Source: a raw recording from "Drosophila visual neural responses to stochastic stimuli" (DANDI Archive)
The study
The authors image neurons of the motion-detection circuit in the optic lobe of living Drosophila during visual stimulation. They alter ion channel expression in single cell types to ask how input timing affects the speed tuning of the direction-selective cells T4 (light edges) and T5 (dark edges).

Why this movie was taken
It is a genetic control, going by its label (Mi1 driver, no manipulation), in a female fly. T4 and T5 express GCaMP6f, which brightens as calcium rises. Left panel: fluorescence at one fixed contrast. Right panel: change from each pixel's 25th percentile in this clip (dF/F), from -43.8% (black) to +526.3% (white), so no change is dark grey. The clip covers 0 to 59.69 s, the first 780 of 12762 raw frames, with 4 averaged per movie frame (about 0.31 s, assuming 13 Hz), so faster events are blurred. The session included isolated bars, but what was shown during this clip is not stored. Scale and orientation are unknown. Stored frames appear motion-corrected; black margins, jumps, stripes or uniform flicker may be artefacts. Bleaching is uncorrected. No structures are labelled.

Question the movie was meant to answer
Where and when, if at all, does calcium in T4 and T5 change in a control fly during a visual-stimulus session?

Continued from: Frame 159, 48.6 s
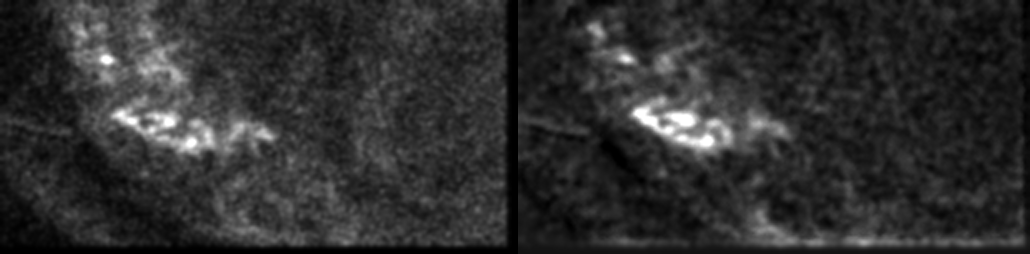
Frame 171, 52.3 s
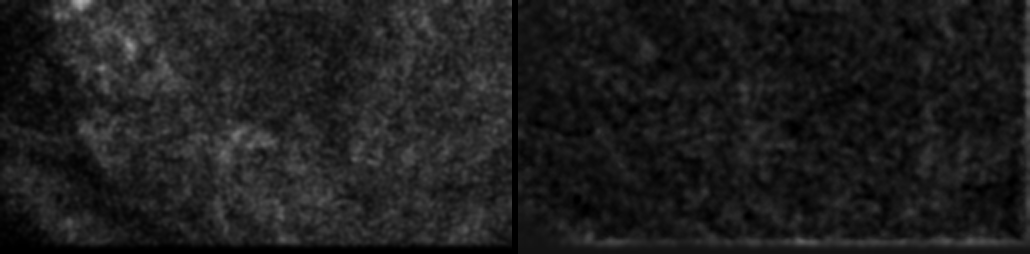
The calcium wave ends and the T4/T5 arbors return to rest. The mesh collapses to faint strands by 49.2 s and is almost gone by 49.8 s. This suggests that drive stopped abruptly and GCaMP6f then decayed, as expected once an edge or bar leaves these receptive fields. No strong new front appears nearer the gap, and the band across it stays quiet, so this crossing did not repeat the reverse wave's ending. The margin clump was barely recruited this time, so the missing tail there says little about how fast its calcium clears.

One punctum in the upper region outlasts the mesh, fading between 49.8 and 50.5 s, perhaps through longer drive or slower clearance in a varicosity.

A weak, diffuse second rise appears from about 49.5 to 51.1 s around the clump at the mesh's rear, in patches above it and in a curved neurite. It could be a small response, but the tissue shifts at the same time, so changing focus could also explain it. By 52.3 s dF/F is near baseline, so the clump's remaining raw fluorescence is mostly resting label.

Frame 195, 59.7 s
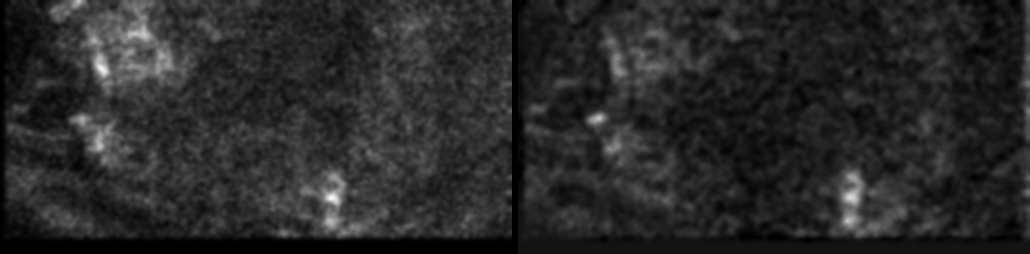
T4/T5 arbors stay at rest for about five seconds, then repeat an earlier pattern as the clip ends. After only a faint diffuse rise in the strip at 57.2 s, GCaMP6f climbs in strip clumps far from the dark gap from 57.5 s and in the band across the gap from 57.8 s. By 58.5 s it is strong in a mesh of these clumps, with a column above them also active. By 59.7 s the column and band have fallen to about half and the mesh has lost its gap-facing half, leaving a row of puncta. Meanwhile the margin arbors, a punctum beside the gap and the neuropil patch farther along the gap brighten.

The same clumps, column, band and gap-side patch became active in the same order from 8.9 to 10.8 s, about 49 s earlier, just before the first forward wave. This match makes spontaneous activity or a chance focus change an unlikely cause and suggests that a similar stimulus has returned. Whether a forward wave follows again lies beyond the clip. Activity at both ends of the strip does not fit one narrow edge, so a broader stimulus, several stimuli or different subtypes could explain this opening pattern.

Changing depth probably adds to the neurites and margin signal near the gap. Overall, this control shows brief, localised calcium responses, often ordered in space, separated by rest.

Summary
T4 and T5 compare inputs from neighbouring points in space that differ in timing, so suitable edge motion lets calcium in and brightens GCaMP6f. In this control fly, the arbors rested near baseline between brief, local responses. After a weak episode near 1 s and staggered patches from 8.9 s, a calcium wave crossed the strip from the margin beside the dark gap between about 11 and 14 s. A second followed the same route at 24 to 26 s. A reverse wave ran toward the gap from 33.2 to 36.9 s, through the strip and the neuropil just above it. Another ran that way from 46.8 to 49 s, but in the band above the strip, while most of the strip stayed quiet. Each group of arbors usually brightened and faded within about a second, as expected if an edge or bar crossed retinotopically neighbouring receptive fields. The margin stayed active longer around 17.2 to 23.4 s and until about 42 s. From 57.5 s to the end, the pattern of 8.9 to 10.8 s returned in the same order.

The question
The movie answers this partly. Calcium clearly changes in T4/T5 processes, locally and repeatedly: in the strip, the band and region above it, the gap margin and sometimes the band across the gap. The clearest evidence is the ordered handover at 11.1 to 13.8, 23.7 to 25.8, 33.5 to 36.9 and 46.8 to 48.9 s, set against rest at 44.6 and 52.3 s. The main bouts also coincide in time with those in several other flies from this dataset, control and manipulated, so they are probably driven by a shared stimulus schedule rather than spontaneous. Depth shifts probably contribute to some neurites and margin signals. Without stimulus records, the movie cannot show which stimulus drove each response, or establish direction or speed tuning. T4 cannot be separated from T5, or dendrites from axons, and a difference from manipulated flies cannot be judged from one clip.

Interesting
1. Both forward waves use the same strip, while the 47 s wave runs the other way in a parallel band just above it. Adjacent lobula plate layers, which hold terminals preferring opposite directions along one axis (PMC5582866), would give such an arrangement. The wave of 33 to 37 s uses both bands, so the separation is not strict; mixed dendrites, stimulus polarity or position are alternatives (low to moderate confidence). Subtype-specific drivers with logged bar directions would test this.

2. The margin takes about five seconds to settle after the reverse wave, with renewed small rises, but only about one second after its peak in each forward wave. Renewed or sustained input is therefore more likely than fixed slow clearance (moderate confidence; focus drift matters). Repeated identical stimuli with a calcium-insensitive red marker would test it.

3. The band across the gap joins at 9, 12, 36 and 58 s but not clearly at 24 or 48 s, and activity runs along it in opposite orders at 12 and 36 s, in parallel with the strip. It may hold a different mix of subtypes, or T4 versus T5, selecting polarity or position (low confidence). Light and dark edges with separate T4 and T5 drivers, imaged in volume, would show whether polarity, direction or depth explains this.

